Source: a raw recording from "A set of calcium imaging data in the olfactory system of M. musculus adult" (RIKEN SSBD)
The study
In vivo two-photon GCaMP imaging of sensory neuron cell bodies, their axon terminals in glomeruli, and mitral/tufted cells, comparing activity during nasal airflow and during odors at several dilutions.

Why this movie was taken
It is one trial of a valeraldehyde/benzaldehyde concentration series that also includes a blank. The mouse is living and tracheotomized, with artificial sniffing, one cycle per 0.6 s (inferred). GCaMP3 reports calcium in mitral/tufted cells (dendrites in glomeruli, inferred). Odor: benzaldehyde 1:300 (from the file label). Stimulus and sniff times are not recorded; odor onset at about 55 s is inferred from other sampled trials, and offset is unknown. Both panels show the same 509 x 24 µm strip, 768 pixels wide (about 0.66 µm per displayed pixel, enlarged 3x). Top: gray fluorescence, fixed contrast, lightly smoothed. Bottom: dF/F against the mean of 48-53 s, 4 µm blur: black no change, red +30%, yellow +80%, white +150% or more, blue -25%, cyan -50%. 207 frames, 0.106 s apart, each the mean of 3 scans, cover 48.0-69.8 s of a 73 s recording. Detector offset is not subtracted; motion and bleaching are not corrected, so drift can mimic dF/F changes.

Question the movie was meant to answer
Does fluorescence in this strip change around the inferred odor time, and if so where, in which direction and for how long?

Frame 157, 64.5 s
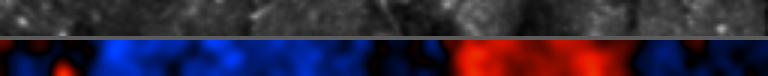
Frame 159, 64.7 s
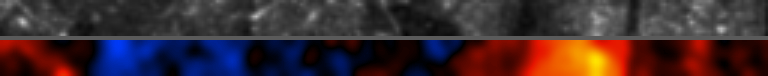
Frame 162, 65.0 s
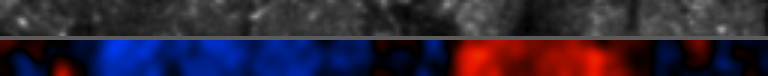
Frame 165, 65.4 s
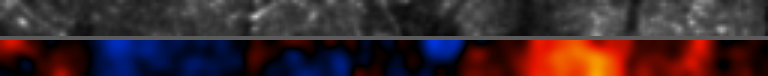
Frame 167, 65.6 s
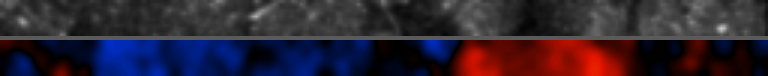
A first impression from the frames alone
Odor suppression and excitation leave two groups of glomeruli cycling in opposite sniff phase for at least 6 s. Seen: before the odor the two glomeruli flanking the broad gap peak together. From about 63.3 s to the end they alternate on a 0.6 s cycle (released glomerulus high at 64.5, 65.0, 66.2, 68.1 and 69.8 s; neighbour high at 64.7, 65.4, 66.0 and 68.3 s). The leader and the patch beside the oblique process side with the neighbour. Two phases in one field exclude common motion, and fixed input latencies cannot explain a change in relative phase. Known: odors shift mitral/tufted phase relative to the airflow-driven rhythm during a stimulus. Less expected is that the shift outlasts the fall of most excitation. The blank reportedly lacks it. Inference: residual odor, adapted sensory axons or altered inhibition splits the groups. The relative flip is solid, but which group moved is less certain than the notes say. Pre-odor peaks from 48.3 to 55.0 s give about 0.61 s per cycle, and projecting this to 63.3 s rather than 0.60 s could reverse the answer.

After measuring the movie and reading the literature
Sniff rhythm flips after the odor stops
In one mouse, after benzaldehyde ended, all five glomeruli it had excited pulsed at a strongly shifted, often nearly opposite moment of the artificial sniff for several seconds, while the one glomerulus it had only silenced returned close to its original moment; leftover odor reaching the nose between sniffs is the leading but untested cause.

Not tested, and needed for any cause: nasal airflow, odor in the nose, axon-terminal activity and repeat trials. The likely source paper could not be read. What follows is one mouse and one trial per condition.

The nose is ventilated artificially every 0.6 s, and airflow alone makes mitral/tufted glomeruli pulse. Before odor, S and N peak together; the first reader saw them alternate after benzaldehyde 1:300 but could not say which moved.

The alternation is real. N lags S by 0.31-0.44 cycle in 10 of 10 cycles from 63.3 s, against about zero before. On the clock taken from the blank, S is displaced by only 0.07-0.08 cycle in both benzaldehyde trials, whereas 10 of 10 benzaldehyde-excited glomerulus-trials are displaced by 0.28-0.49. The excited glomeruli moved. In N the change falls between 61.0 and 61.8 s, near the inferred odor offset.

Processing did not create it. Image motion is about 0.1 pixel, three detrending methods agree, and synthetic in-phase signals on decaying plateaus, averaged and filtered like the movie, never shifted by more than 0.07 cycle while a planted inversion was recovered. Two phases coexist in the same frames with borders at glomerular edges.

The effect is not general. Valeraldehyde 1:900 flips only N (1 of 5 excited), 1:8100 none (0 of 2) and the blank none (0 of 6), giving 11 of 17 excited glomerulus-trials. Within each odor it is stronger at the higher dose, but that is two doses each.

The leading account (inference, about 50%) is incomplete clearance: clean inhaled air dilutes retained odor, which rebuilds between sniffs and drives responsive glomeruli in the other half-cycle. Residual odor after offset is recognised in a comparable artificial-inhalation study (PMC6597857). N fits, since it stays above baseline. Three results count against this as the whole story. Six of 11 flips occur at or below baseline mean, so the normal airflow response is also missing. Four of five glomeruli excited by valeraldehyde 1:900 do not flip. The step from odor phase to post-odor phase is not uniformly half a cycle; in valeraldehyde 1:900, N's path also fits a steady phase advance. Adapted sensory neurons or changed bulbar inhibition may therefore contribute or be the main cause.

What is left as possibly new is narrow: after benzaldehyde, excited glomeruli hold a shifted, often nearly opposite, sniff phase for several seconds beside one suppressed glomerulus that keeps its own. Ten searches found no print description, but Iwata et al. 2017 remains unread. Decisive tests are a flow and odor record behind the nose, a forced purge, and axon-terminal imaging in the same trials.

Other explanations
1. Sensory-neuron after-effect (about 20%): adapted or hyperpolarized axons no longer follow, or are suppressed by, airflow. For: 6 of 11 flips occur without raised mean. Against: N's raised mean; Val900 A, L, P and E were excited without flipping.
2. Bulb circuit change (about 22%): altered inhibition, or a shift from tufted- to mitral-dominated signal, classes that lock to different sniff phases (PMC7378796). For: the signal pools both; flips at baseline mean. Against: N's change within about a cycle at offset; Val8100 N was strongly driven without flipping. Not excluded.
3. Continuous phase advance with drive (about 5%): odor already advances N by 0.11-0.29 cycle. For: in Val900, N runs -0.30, -0.35, then +0.44 (= -0.56), +0.35 (= -0.65), compatible with a steady advance. Against: in Bz300 N stays near +0.40 for about 7 s as amplitude falls.
4. S moved instead (about 1%): S shifts only 0.07-0.08 in 2 of 2.
5. Motion, averaging, detrending or clock slip (<2%). Three detrending methods agree within about 0.03 cycle for the flipped glomeruli, 0.07 at worst. 300 synthetic in-phase traces on a decaying plateau, put through the 3-scan averaging and filter, never shifted more than 0.07; a planted 0.45 was recovered as 0.45 ± 0.02. The blank clock does not slip.

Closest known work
Nearest opened: PMC6597857 (artificial inhalation, two-photon). Same: small transients just after odor 'likely reflect incomplete clearance of odorants from in front of, or inside, the nasal cavity'; some cells suppressed by clean-air inhalation. Differs / left as new: a sustained, nearly opposite sniff phase after offset in odor-excited glomeruli, beside a glomerulus that keeps its phase; not in the passages read.
PMC7378796 (opened): mitral and tufted cells lock to different sniff phases, odor shifts mitral phase; no post-odor reversal in passages read.
PMC9008203 (opened; review): external odor on inhalation, internal/retronasal on exhalation; no post-odor data in passages read.
PMC3626767 (opened): retronasal maps, no post-odor phase in passages read. PMC8059884 (opened): some glutamate signals return slowly after offset; no reversal in passages read.
PMC3027679, PMC5179112, PMC4672005, PMC7335155, PMC13116878 (opened, passages only): no match.
PMC3761593 (Patterson 2013, odor afterimage): could not be opened; phase content unknown.

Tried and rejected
Rejected: image motion, saturation; 3-scan averaging and detrending; a 0.61 s cycle and sniff-clock slip; S as the mover. Also rejected: 'any odor excitation flips phase' (11 of 17 only) and 'a flip needs a raised mean' (5 of 11 only). Corrected from my first draft: my probability for residual odor was too high, and 'half-cycle step' holds for N with benzaldehyde but not everywhere. Ten searches found no phase reversal at odor offset. Not testable here: axon terminals, airflow, purge, repeats, other mice.

